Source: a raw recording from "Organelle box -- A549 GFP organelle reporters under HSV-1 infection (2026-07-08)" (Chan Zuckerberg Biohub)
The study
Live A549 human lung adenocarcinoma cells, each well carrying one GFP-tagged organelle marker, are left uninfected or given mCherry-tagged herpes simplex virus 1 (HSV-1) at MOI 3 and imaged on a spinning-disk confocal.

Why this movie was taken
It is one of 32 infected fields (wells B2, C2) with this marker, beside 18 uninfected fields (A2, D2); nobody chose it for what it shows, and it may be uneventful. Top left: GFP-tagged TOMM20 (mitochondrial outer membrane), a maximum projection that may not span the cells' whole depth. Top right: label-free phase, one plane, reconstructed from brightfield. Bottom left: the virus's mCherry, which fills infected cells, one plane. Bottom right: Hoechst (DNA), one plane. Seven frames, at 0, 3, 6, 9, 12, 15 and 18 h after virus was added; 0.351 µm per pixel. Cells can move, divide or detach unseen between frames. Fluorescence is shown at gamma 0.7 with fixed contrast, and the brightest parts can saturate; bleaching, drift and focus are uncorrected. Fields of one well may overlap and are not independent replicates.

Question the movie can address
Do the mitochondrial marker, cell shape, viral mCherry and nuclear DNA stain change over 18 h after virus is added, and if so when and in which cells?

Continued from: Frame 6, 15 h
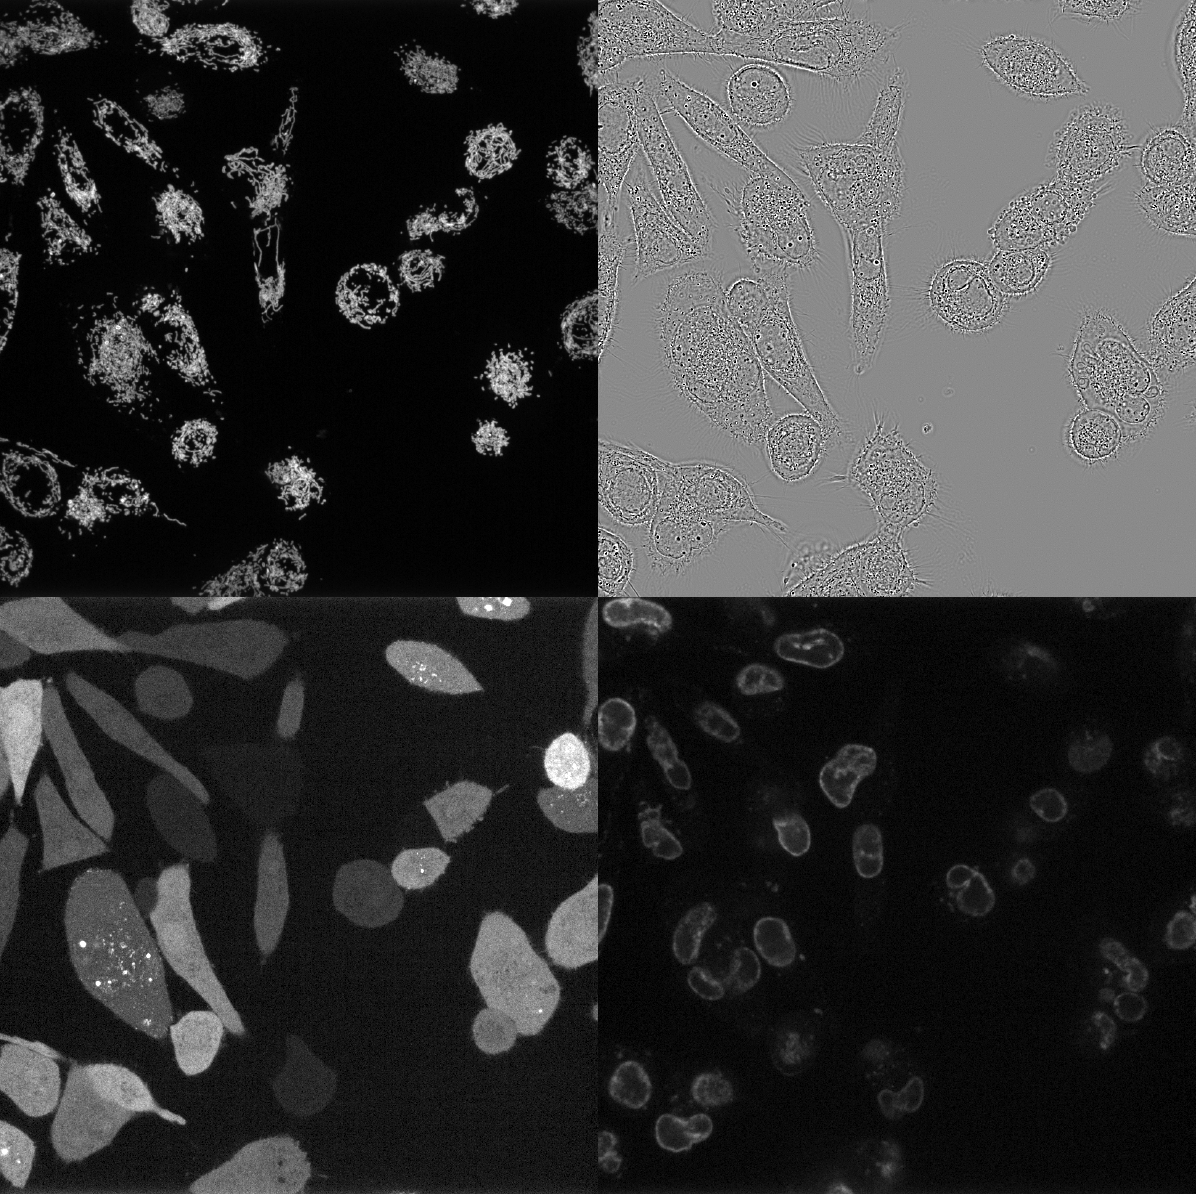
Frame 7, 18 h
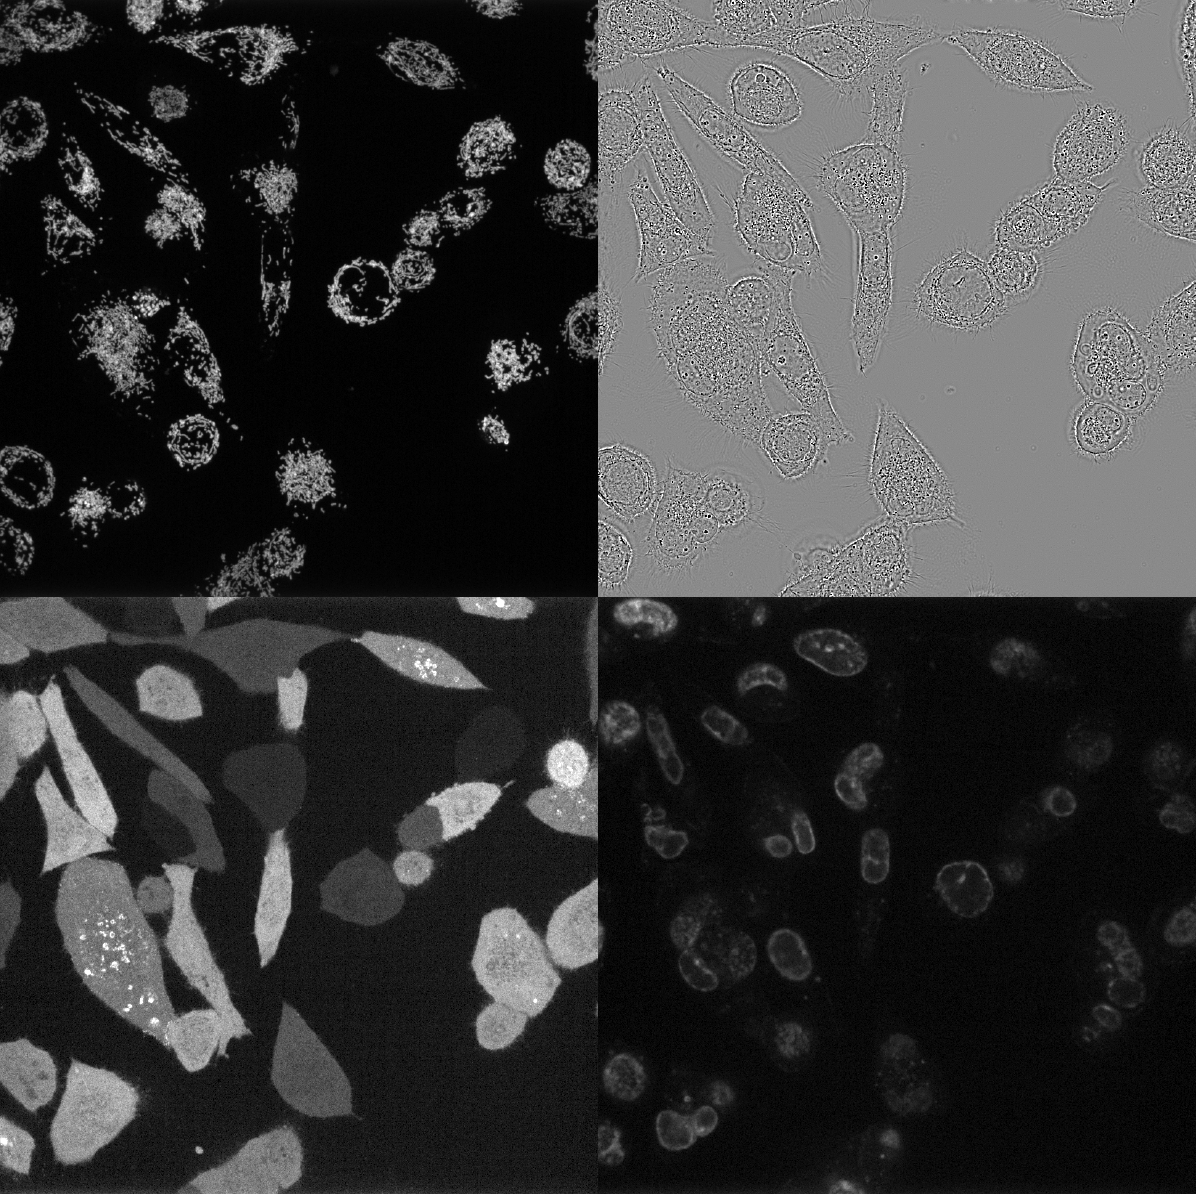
Viral gene expression is still climbing mainly in the late starters. The spindle cell beside the central gap is much brighter in mCherry, its faint neighbour is now clearly positive, and the top cell of the right-hand chain has just become detectable. Several early cells have changed little, so their reporter may be nearing a plateau.

The spindle's long parallel tubules have become rows of short pieces, probably through fission, while its outline remains elongated. Fragmentation there followed detectable mCherry and did not require rounding. Its neighbour has instead drawn its mitochondria into a compact mass while rounding up.

The central-chain cell has partly respread, but keeps its mitochondrial ring around a larger-looking, rimmed nucleus, consistent with expanding viral compartments, although focus may contribute.

The mCherry bodies in the large lower-left cell are more numerous and many look hollow, favouring vesicles over solid aggregates. Most infected cells remain attached and retain mCherry, so widespread lysis has not begun by 18 h.

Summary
HSV-1 takes over the nucleus to express and replicate its genome, and here that takeover spread unevenly through an A549 sheet. At 0 h the cells were flat, with short perinuclear mitochondria, textured nuclei and no mCherry. By 3–6 h mitochondria in many cells had lengthened into tubules, probably because fusion outpaced fission, while many cells retracted or rounded. Viral mCherry appeared in three cells by 6 h, about fourteen by 9 h, about 25 by 12 h and almost all by 15 h; late starters were still brightening at 18 h. From 9 h, DNA stain formed rims around darker interiors, first noted in mCherry-positive cells and widespread by 15 h. Growing viral replication compartments probably displaced the chromatin. Between 6 and 15 h three pairs of neighbours merged into single cells, probably by fusion. By 15–18 h most mitochondria were short pieces, arranged as rings, compact masses or scattered rows. Cells ended variously round, spindle-shaped or respread, and most remained attached, so widespread lysis had not begun.

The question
Largely answered. All four readouts changed. mCherry timing is clearest: first seen at 6 h, in almost all cells by 15 h. DNA rims are clear from 9 h and widespread at 15–18 h, although focus alters individual nuclei; the uninfected fields checked keep textured, unrimmed nuclei. Hoechst fell most by 6 h, far more than in uninfected fields, so bleaching alone cannot explain it, although stain loss, chromatin change and cell height remain possible. Mitochondria joined into longer tubules by 3–6 h in three infected fields but in neither uninfected field measured, in line with earlier work (PMC11045090). They then shortened by 15–18 h to about the uninfected level, so their arrangement is the more distinctive late change. Cell cover shrank from 3–6 h, including around mCherry-negative cells, while uninfected fields filled their gaps. Early retraction therefore goes with virus addition, though these fields cannot say whether each mCherry-negative cell was infected.

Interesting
1. Three adjoining pairs lose their border and share mCherry and mitochondria: lower right by 9 h, lower left by 12 h, lower margin by 15 h. Viral glycoproteins could fuse them (PMC10892784). I am fairly confident of merging, less so of mechanism, because 3 h gaps hide the act. Faster imaging with a membrane dye, or antibody blocking of gD, would test it.

2. The large lower-left cell shows mCherry specks at 12 h and larger bodies at 15 h, many apparently hollow at 18 h; the upper oval cell has similar ones. They could be lysosomes or autophagic vesicles. Their presence is certain, their identity is not. LAMP1 and LC3 staining, or bafilomycin, would test this.

3. A cell with barely detectable mCherry at 15 h already has a strong DNA rim. Nuclear remodelling may precede reporter build-up, or reporter output may be low there. I am confident of the mismatch, less so of its cause. ICP8 imaging with mCherry, at shorter intervals, would order the events.

4. The spindle cell beside the central gap keeps long tubules at 15 h, after mCherry appears, then shows rows of short pieces at 18 h without rounding. Fission may therefore be separable from rounding; confidence is moderate, from one cell. Drp1 inhibition and microtubule imaging would test it.

